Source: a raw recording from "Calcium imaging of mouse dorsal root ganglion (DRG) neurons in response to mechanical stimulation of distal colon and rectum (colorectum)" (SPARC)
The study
The authors record calcium signals from dorsal root ganglion (DRG) neurons while stimulating the attached colorectum, first mechanically (distension, mucosal shear) and then with chemicals (acidic hypertonic solution, inflammatory soup), to characterize the afferents and locate them among thoracolumbar and lumbosacral ganglia.

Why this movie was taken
It is one of many such recordings, not chosen for what it shows. It films the T13 ganglion of mouse 20200611 (male, 20 weeks, zymosan group), live ex vivo and still connected to the colorectum. VGLUT2 sensory neurons express GCaMP6f, brighter when calcium rises; widefield. The stimulus, read from the file name, is probably graded distension (15 to 60 mmHg); onset times are not recorded. Only a small share of a ganglion's neurons serve the colon. Top panel: fluorescence as deposited, reduced in size. Bottom panel: same field, aligned, each spot's rise over baseline relative to its surroundings (black none, white 4%), lightly smoothed; it hides field-wide changes, and focus shifts, movement, debris or dust can light it up. 175 frames, one in 12 of 2100 kept, over about 35 s (estimated from this mouse's other recordings), so brief events can be missed. Scale not recorded.

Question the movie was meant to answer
Do any neurons in this ganglion change their calcium signal during the recording and, if so, which and when?

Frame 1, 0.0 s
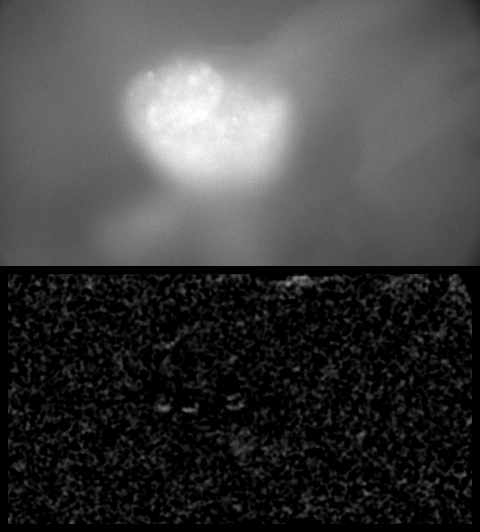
The T13 dorsal root ganglion houses the cell bodies of sensory neurons, each with an axon that splits toward the periphery and the spinal cord. A few of them probably reach the colorectum through the splanchnic nerves, since T13-L1 ganglia supply it in mice (PMC6513768). When the gut wall stretches, mechanically gated channels depolarize the endings and spikes travel inward; those that invade the soma open voltage-gated calcium channels, and GCaMP6f in the VGLUT2 neurons brightens, then fades over one to a few seconds after a spike train as calcium is cleared. The likely distension steps ask which cells respond and at what pressure; zymosan inflammation can sensitize such afferents, though one recording cannot show that.

Most of the ganglion looks at rest. Its packed somata give a strong steady glow, with individual cells resolved mainly in one lobe and the rest blurred by out-of-focus light, while dim bands leaving the ganglion are probably its nerve and roots. Resting brightness reflects indicator amount and depth as well as calcium, so bright cells are not necessarily active. Most of the faint marks are thin crescents, the rims of rings broader than any resolved soma, so they are probably dust on the optics. One mark, in blurred tissue below the outer bright somata, is fuller and about 1% up: possibly a cell body already raised when the recording starts.

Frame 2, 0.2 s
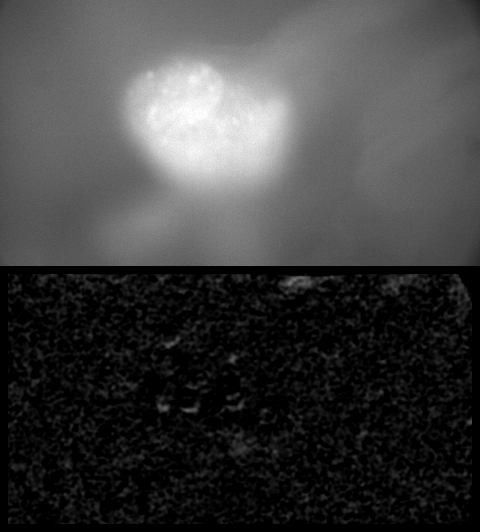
The ganglion's neurons show no new response: over these 0.2 s no resolved soma brightens as a filled, rounded spot. GCaMP6f usually rises within roughly a tenth of a second of a spike burst, so a strongly firing, in-focus cell should have begun to show. Weak or single-spike responses, or firing in the blurred deeper cells, could still be missed against the bright resting glow.

The thin arcs stay in the same places, with another short arc slightly clearer along the upper part of the cell-rich lobe. Calcium entering a soma should light the whole cell body, so rims of this kind fit dust shadows or a small offset from the baseline position better than firing. Two marks are not arcs: the fuller patch below the outer bright somata, still raised, and a small spot beside the lobe, about 1% up. Either could be a neuron with slightly raised calcium, but 0.2 s is too short to tell. The faint patches at the field's margin lie outside the ganglion and give no evidence of neuronal activity.

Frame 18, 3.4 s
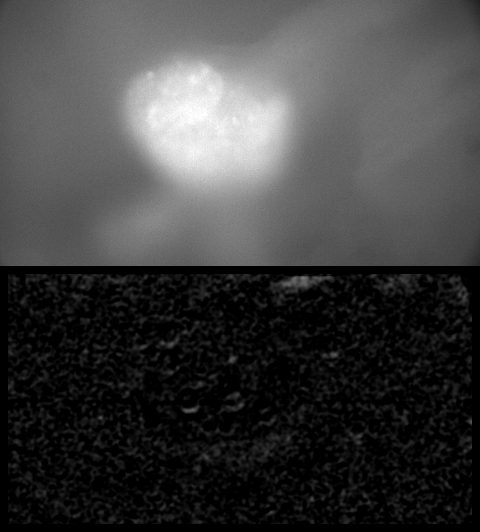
One blurred cell body below the outer bright somata probably finishes a calcium transient as the recording begins. Its filled patch starts a little over 1% up, falls to less than half by about 2 s and is nearly gone by 3.4 s. That smooth fall, with a time constant near 2 s, is the pace expected when calcium is cleared from a soma after a spike train. The field does not shift during these seconds and the arcs nearby hold their strength, so tissue movement does not explain it. Its rise came before the first frame, so neither its cause nor its peak is known, and a local change in focus remains possible.

The other neurons stay quiet, with no soma filling in and then decaying. Two arcs keep the same place and strength for over three seconds, unlike calcium after a brief burst, and they are rims of rings larger than the resolved cells, so dust is the better reading.

A faint haze along the ganglion's lower margin comes and goes without cell-like outlines, and a small spot that appears late lies outside the ganglion, so neither points to a responding neuron. No distension step can be inferred from one cell caught in decline.

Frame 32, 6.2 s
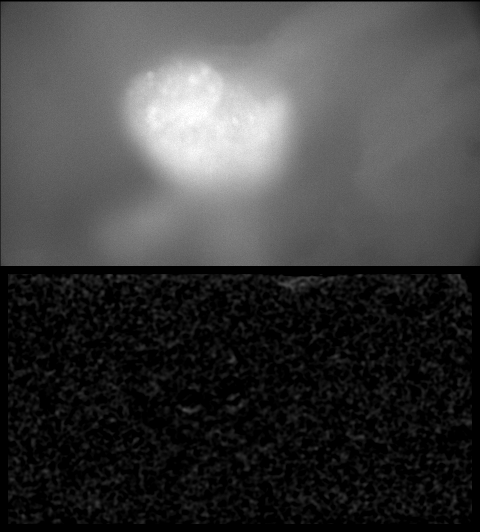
Most T13 neurons remain quiet through 6.2 s, with no resolved soma brightening as a whole cell and then decaying. The one new mark is a broad, very faint patch at the lower edge of the outer bright somata, which rises by about 0.7% between roughly 4.5 and 5.6 s and then holds. It is filled, so a blurred soma taking up calcium could produce it, but it appears just as the field begins to shift.

The arcs persist to 5.8 s, then weaken together at 6.2 s, along with the patch at the field's margin, outside the ganglion. Separate neurons would not be expected to drop in step with non-ganglion tissue. The whole frame at 6.2 s is also displaced, with a thin dark border, as when a moving preparation is brought back into register; shadows of dust fixed to the optics would then slide off their baseline places together. The somata keep their sharpness, so the focus has not clearly changed. The preparation may have been tugged through its nerve by the gut, but an instrumental cause is equally possible, so this does not mark a distension step. The haze along the ganglion's lower margin also fades without ever resolving into cells.

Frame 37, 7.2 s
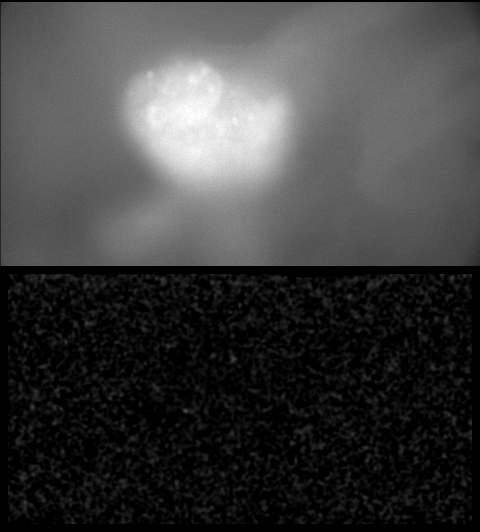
The T13 neurons give no new response through 7.2 s: no resolved soma lights up as a whole cell and decays, whether or not distension has begun.

The arcs fade further, unevenly, until only traces are left, while the patch outside the ganglion sinks into the noise by about 6.8 s. The somata of the cell-rich lobe remain as well resolved as before. The arcs are therefore going because their position relative to the tissue has changed, not because calcium is being cleared, which adds to the case that they are shadows of dust.

The small spot beside the cell-rich lobe, present since the start, is still there, only slightly weaker than at first. It has never shown a burst-like rise and decay, so a steady baseline offset is likelier than firing, though a slow fall of calcium in a small cell cannot be excluded. The broad patch at the edge of the outer bright somata also holds without growing. With the arcs nearly gone, a true soma response should now be easier to recognize.

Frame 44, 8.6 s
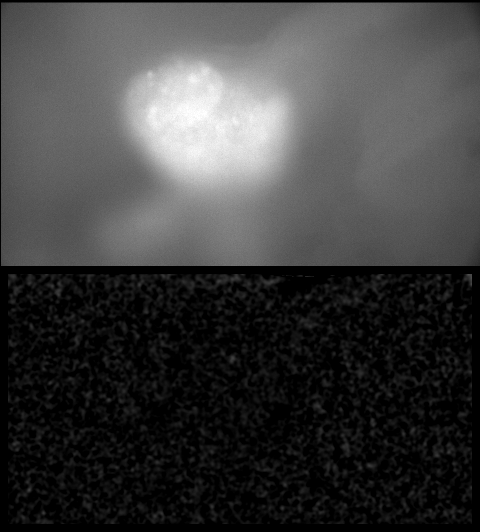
The T13 neurons remain quiet through 8.6 s, and no cell body fills in and then decays. The last traces of the arcs are gone, so the ganglion now offers a nearly flat background against which even a modest calcium rise in an in-focus soma should show. The small spot beside the cell-rich lobe is still present, close to its earlier strength and with no burst-like rise. One small cell within the lobe is about 1% dimmer than at 6 s; calcium could be falling there, but the change comes with the field shift, so it may be only displacement.

What is new lies outside the ganglion: between 7.6 and 8.0 s a faint haze appears along the band that is probably its nerve or root, next to a darkened patch, and weakens by 8.6 s. The darkening lies where the bright patch at the field's margin was before, so the same structure has passed from one side of its baseline place to the other. Calcium entering axons would not do this; the band or the optics has shifted slightly. A gut being distended could tug on it, but with no soma responding this does not date a pressure step.

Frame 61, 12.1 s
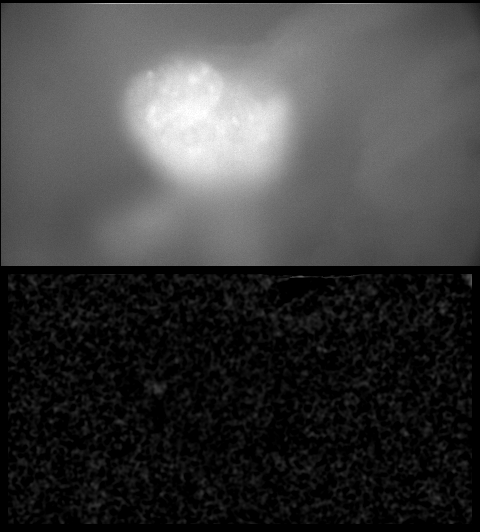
The broad patch at the lower edge of the outer bright somata becomes clearer and is now a candidate for a calcium rise. It lies near the noise from about 9.3 s, strengthens at 11.5 s and is still there at 12.1 s. It reaches only about 1% and builds over a couple of seconds. It is filled rather than crescent-shaped and wider than the sharp somata, as a neuron below the plane of focus would look.

A neuron firing slowly could accumulate calcium this way. A slowly adapting stretch response is possible, though in mice splanchnic muscular afferents are uncommon and adapt faster than pelvic ones (PMC6288476). The same site first brightened as the field began to shift, and a darkening lies just below it at 12.1 s, so a change in depth or position remains plausible. A rise that then decays would argue for firing.

The small spot beside the lobe has faded close to the noise by 12.1 s. Deep in the lobe, the small cell that was dim at 8.6 s has recovered and starts to rise above baseline; the other somata remain quiet.

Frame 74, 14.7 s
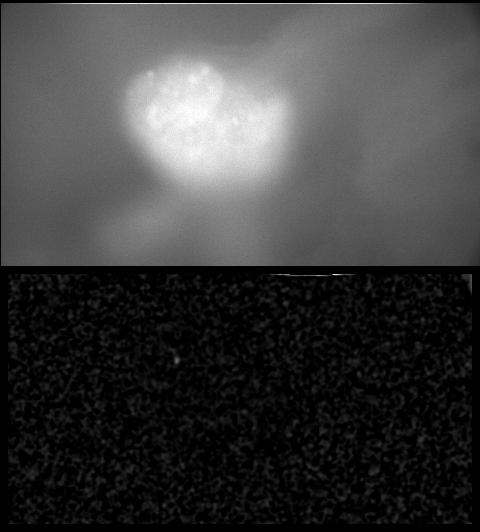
One small neuron within the cell-rich lobe shows the first rise and partial fall typical of a calcium transient. It emerges around 12.1-12.5 s, peaks near 13.6 s at just under 2%, and dips before a smaller second peak at about 14.7 s, always in one place. A small soma loaded by a few spikes and then clearing calcium could do this. The rest of the lobe stays as sharp as before and neighbouring somata do not change, so a general shift of focus is unlikely; a local movement of this one cell cannot be excluded at so small a signal.

The broad patch at the edge of the outer bright somata weakens from 12.5 s and is lost in the noise by about 13.9 s. Clearance of calcium after slow firing in a blurred cell could produce that fade, and so could a slight change in depth. The other resolved neurons remain quiet, so no distension step can be inferred.

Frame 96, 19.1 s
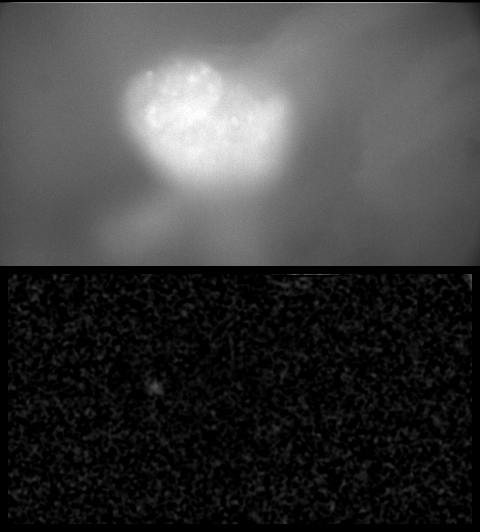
The broad patch at the edge of the outer bright somata brightens again, in the same place as the patch that faded by 13.9 s. It is near baseline at 16-17 s, rises from about 17.5 s, is clear at 18.3 s and stronger by 19.1 s, though only about 1% up. It is filled and rounded but wider than the sharp somata, which suits a neuron below the focal plane resuming slow firing, and recurrence at one site makes random noise unlikely. The lobe's sharpness has not changed since 14.7 s, so general refocusing does not explain it, but the frame has begun to jitter sideways, so displacement is not excluded. A decay while the cells stay sharp would favour firing.

The small neuron deeper in the lobe peaks once more at about 16.0 s, reaches a low near 16.9 s, returns faintly at 18.3 s and is close to baseline at 19.1 s. These uneven bumps of decreasing size could follow sparse, irregular spikes, but each is only about 1%. Other resolved neurons remain quiet, so no distension step can be dated.

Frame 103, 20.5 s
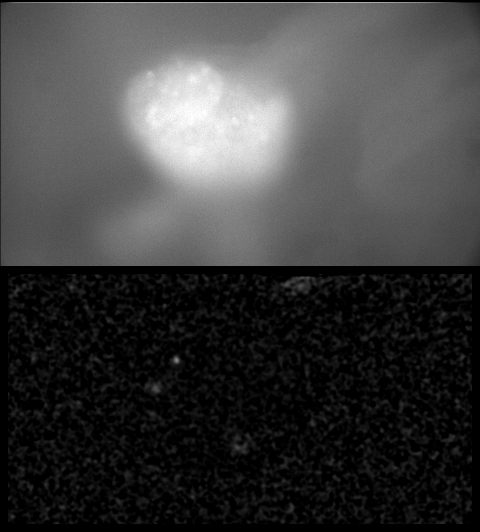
The small neuron in the cell-rich lobe that brightened at 13.6 s brightens again, more strongly. It starts at about 19.5 s, reaches about 2.5% at 20.1-20.3 s and is only slightly weaker at 20.5 s, in exactly the same place. Calcium accumulating over repeated spikes could climb like this over most of a second. The spot is the size of a small soma, and other somata of the lobe neither brighten nor blur with it, so the sideways jitter of the frame is an unlikely cause. A depth change confined to this cell remains possible.

The broad patch at the edge of the outer bright somata persists at nearly full strength. Having lasted about two seconds, it would require continued firing rather than one brief burst.

A broader, ring-like mark also appears at the ganglion's blurred lower margin by 20.1 s and is already weaker at 20.5 s. A deep, defocused soma could make a ring, but its onset with the jitter and the growing patch at the field's edge favours displacement or dust. No coordinated neuronal response marks a distension step.

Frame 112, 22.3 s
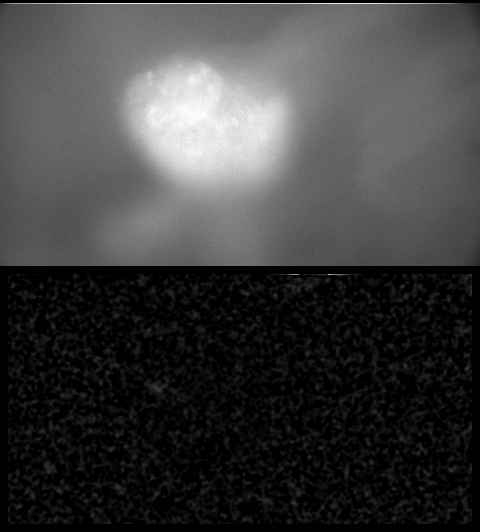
The small neuron in the lobe completes a rise and fall, the clearest transient-like event so far. Its signal declines slowly until about 21.3 s, weakens by 21.7 s and is lost in the noise at 22.1-22.3 s. A rise of under a second, a plateau of about a second and a fall over roughly one more second would suit a short spike train followed by calcium clearance. The neighbouring somata stay level and just as sharp while it falls, which argues against a shared focus change.

Some movement does occur at the same time: the patch outside the ganglion fades, and the frame's border changes. The broad patch at the edge of the outer bright somata dims too, but only by about half, so the two candidates do not switch off together and a single shift does not account for both. The ring at the blurred lower margin is gone by 21.1 s, ahead of the others, and never resolved into a soma. No group of neurons responds together, so no distension step can be dated.

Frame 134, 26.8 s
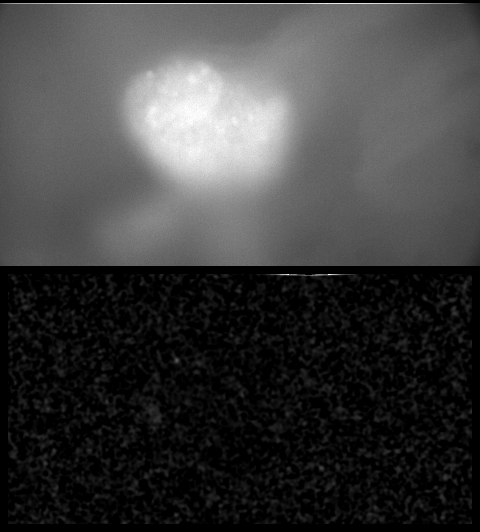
The small neuron in the cell-rich lobe starts to brighten again after its fall. It is near baseline at 23 s, shows slight bumps at about 23.5 and 24.5 s, then climbs from about 25.4 s to about 1.6% at 26.6 s and is a little weaker at 26.8 s, in the same place as its two earlier rises. Recurrence in one fixed, soma-sized spot makes random noise unlikely, and the lobe's somata are no sharper than before, so renewed low-rate firing is a reasonable reading, though the rise is still small.

The broad patch at the edge of the outer bright somata is slightly stronger at 23.1 s, then fades gradually, still faintly present at 25.3 s and almost gone by 26.8 s. A blurred neuron whose firing tails off, or a slow change in depth, could produce this.

A second diffuse patch emerges by 26.8 s, below the first rather than on it, so it is not a return of the earlier candidate. No group of neurons responds together, so no pressure step can be inferred.

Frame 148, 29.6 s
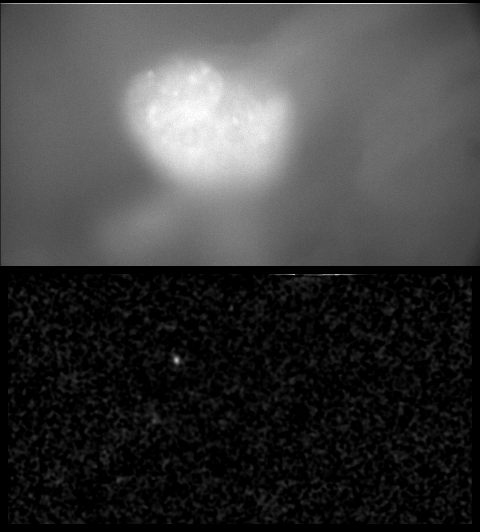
The small neuron in the cell-rich lobe now gives its strongest rise. Its spot sinks almost into the noise at 27.2-27.4 s, returns at 27.8 s, climbs steeply to about 2.6% by 28.8 s and levels off near 2.9% at 29.6 s, without moving. It is compact and rounded, and coincides with a small cell that stands out more clearly in the ganglion itself than it did at the start. It is the same cell that rose near 13.6 and 20 s. Repeated spikes loading the soma, then balanced by clearance, would give this climb and plateau.

Neighbouring somata, equally bright and sharp, show no matching rise, and the lobe is no crisper than before, so sideways shift or general refocusing is unlikely. One cell moving at its own depth is still possible, but it would have to do so repeatedly and alone.

The diffuse patch below the outer bright somata weakens after 27.8 s but is still faintly present at 29.6 s, without becoming cell-shaped. One candidate cell cannot date a distension step.

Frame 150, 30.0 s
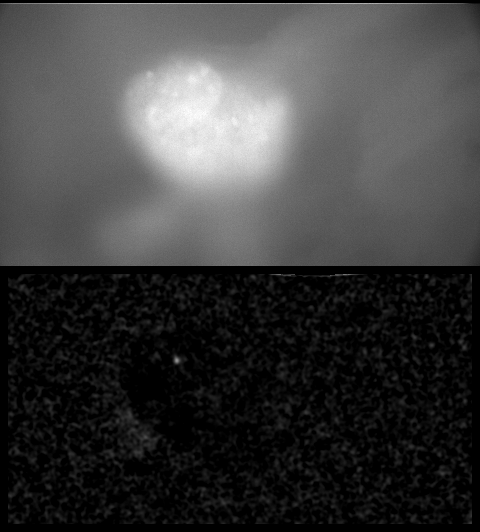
The small neuron in the cell-rich lobe stops climbing: its spot is about as strong at 29.8 s as at 29.6 s, then a little dimmer at 30.0 s, in the same place. If it was firing, calcium entry has slowed and clearance is beginning to win. But the lobe's somata also look softer at 30.0 s, so the same dimming would follow from one bright cell slipping out of focus. This small drop is therefore not yet the decay that would confirm a spike train.

The ganglion itself seems to be moving. A diffuse haze spreads along its lower outer margin by 29.8 s and strengthens by 30.0 s, while the adjoining interior, including the outer bright somata, goes dark relative to its surroundings. Calcium entering neurons would not pair a brightened rim with a darkened interior; a displaced or blurred edge would. A tug from the distending gut is possible, but no other soma responds, so this does not date a pressure step.

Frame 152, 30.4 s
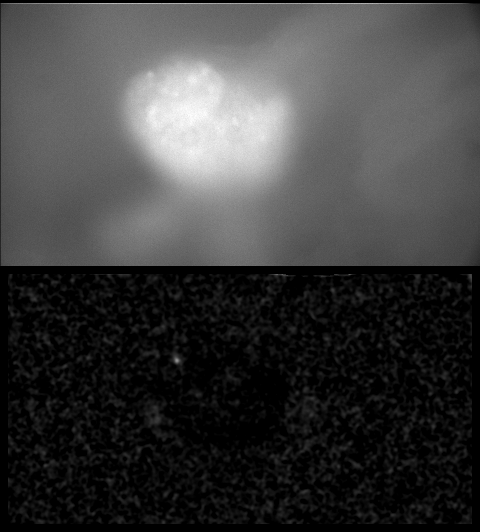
The small neuron in the cell-rich lobe keeps most of its signal through 30.4 s. It dips to about 2.1% at 30.2 s and turns up slightly by 30.4 s, in the same place. The dip coincides with a brief loss of sharpness across the whole ganglion, which also dims by more than 1%, so blur is a likelier cause than a pause in firing. Because calcium in this cell type can take a second or more to clear after a spike train, holding on for 0.4 s does not by itself show continued spiking.

Meanwhile, the disturbance of the ganglion changes pattern. The broad haze at its lower outer margin largely fades by 30.2 s, and by 30.4 s only the smaller diffuse patch seen before remains near there, with a faint new haze at the opposite margin and the darkened interior now toward that side. The neuron was raised well before this disturbance and survives it, so the blur did not create its signal, although it did shape it briefly. No other soma joins in, so there is no population response that would mark a distension step.

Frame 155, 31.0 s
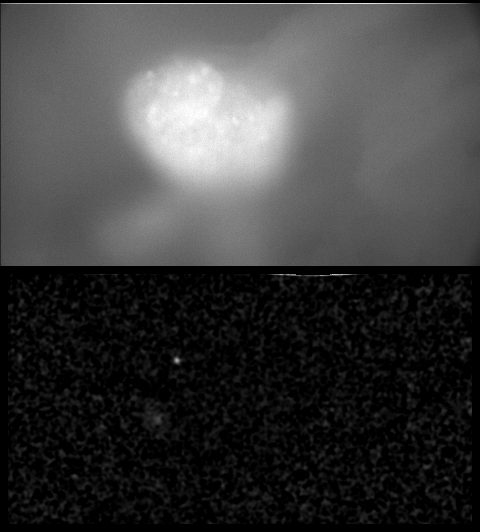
The small neuron in the cell-rich lobe regains its signal, rising from about 2.2% at 30.4 s to 2.6% at 31.0 s, in the same place. The lobe's somata sharpen again over the same 0.6 s, so this recovery mainly shows the cell coming back into view after the blur. It has now stayed raised for about three seconds since its climb, and calcium left from a single brief burst would have fallen substantially by now; a firing cell would need continued spikes to offset clearance. There is still no decay to complete the test.

The disturbance of the ganglion is settling: the darkened interior and the haze at the opposite margin are nearly gone by 30.8 s. The diffuse patch below the outer bright somata is a little clearer at 30.6-30.8 s and persists. It is filled but broad, with no cell outline, so a neuron below the focal plane or a small residual displacement could produce it. No other neuron joins in.

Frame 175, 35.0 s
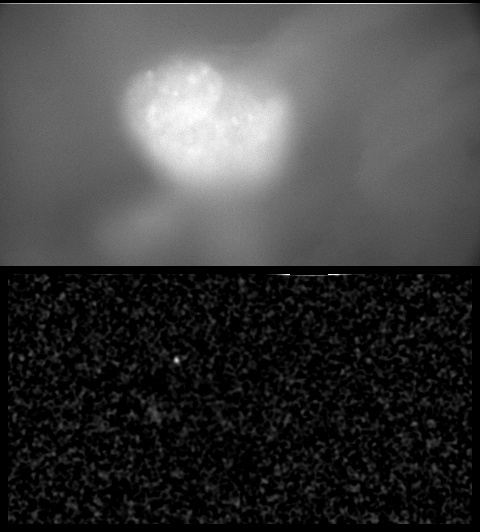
The small neuron in the cell-rich lobe keeps a raised, uneven signal to the end of the recording. It reaches about 3% at 31.6 s, falls by nearly half to a low at 32.6 s, recovers partly, stays lower until about 33.8 s, then climbs to its highest level, just over 3%, at 35.0 s, always in the same place. The first dip lasts over a second and is larger than the frame-to-frame noise. Neighbouring somata do not dip with it, so a lull in firing with calcium clearing, then renewed spikes, fits better than shared focus drift. In this ganglion's two shear-flow recordings the same spot also brightens and fades by a few percent, so it may be spontaneously active rather than driven by distension. A local movement in depth is less likely but not excluded.

The diffuse patch below the outer bright somata strengthens after 32.4 s and stays raised to the end, although the background is grainier at 35.0 s. It is broad and under 1%, so a blurred neuron and a small displacement remain equally possible. No other resolved soma joins in, and no population response dates a distension step.

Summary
The T13 ganglion holds sensory cell bodies, a few of which probably serve the colorectum. When stretch makes an afferent fire, spikes that invade its soma let calcium in, and GCaMP6f brightens. Here most resolved neurons stayed quiet for 35 s. One small neuron in the cell-rich lobe was the exception: from near baseline until 12 s it rose repeatedly in one fixed place, to just under 2% near 13.6 s, to 2.5% at 20.1-20.3 s with a return to baseline by 22.3 s, to 1.6% at 26.6 s, and from 27.6 s to about 3%, where it stayed with dips to 35.0 s. A blurred soma below the outer bright cells faded over the first 4 s, as if ending a transient. A broad patch at the edge of those cells rose by about 1% at 11.5-12.5 s and again from 17.5 s, fading by 27 s, partly in step with movement; another below it rose after 26 s. Thin arcs from 0 to about 6 s were rims of rings, probably dust, and vanished as the field shifted. The whole ganglion blurred briefly near 30 s. No group of neurons rose together.

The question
Yes, probably, for one neuron. The small lobe cell changed its signal several times (peaks at 13.6, 20.1-20.3 and 26.6 s, raised from 27.8 s to the end) while its neighbours did not, and its fall at 21.3-22.3 s happened with the lobe in steady focus. A local depth change is less likely but not excluded. The cell that faded over 0-4 s is a second candidate, its rise unseen; the two broad patches are weaker. Without stimulus times, no rise can be tied to distension. In another recording of this ganglion, at a different focal depth under the same probable stimulus, at least four somata rose by 6-10% and decayed over seconds; nothing that strong happened here. Deep, weak or brief responses could be missed, so quiet cells are not proven non-responders.

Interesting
1. One neuron kept switching on and off. It brightened and faded by a few percent in this ganglion's two shear-flow recordings too, which suggests ongoing, perhaps spontaneous activity rather than a distension response. A slowly adapting afferent is less favoured, because splanchnic muscular afferents are uncommon and adapt faster than pelvic ones (PMC6288476). Confidence is moderate that the signal is calcium, low for its cause. Unstimulated recordings, then repeated time-stamped distensions with a calcium-insensitive reference dye, would separate these; retrograde tracing from the colon would show its target.

2. A blurred soma fell with a time constant near 2 s in the first seconds, similar to clear transients in other recordings of this ganglion, while the field held still. It may have fired just before the recording began. Confidence is low to moderate. All 2100 frames, and longer recordings started well before any stimulus, would show whether it fires again.

3. Most resolved neurons showed no clear firing, although this mouse was in the zymosan group. Any sensitization might show only during stimulation or in few cells, but one ganglion is weak evidence. Long unstimulated recordings from zymosan and control ganglia, with a final depolarization to confirm that cells can respond, would test this.

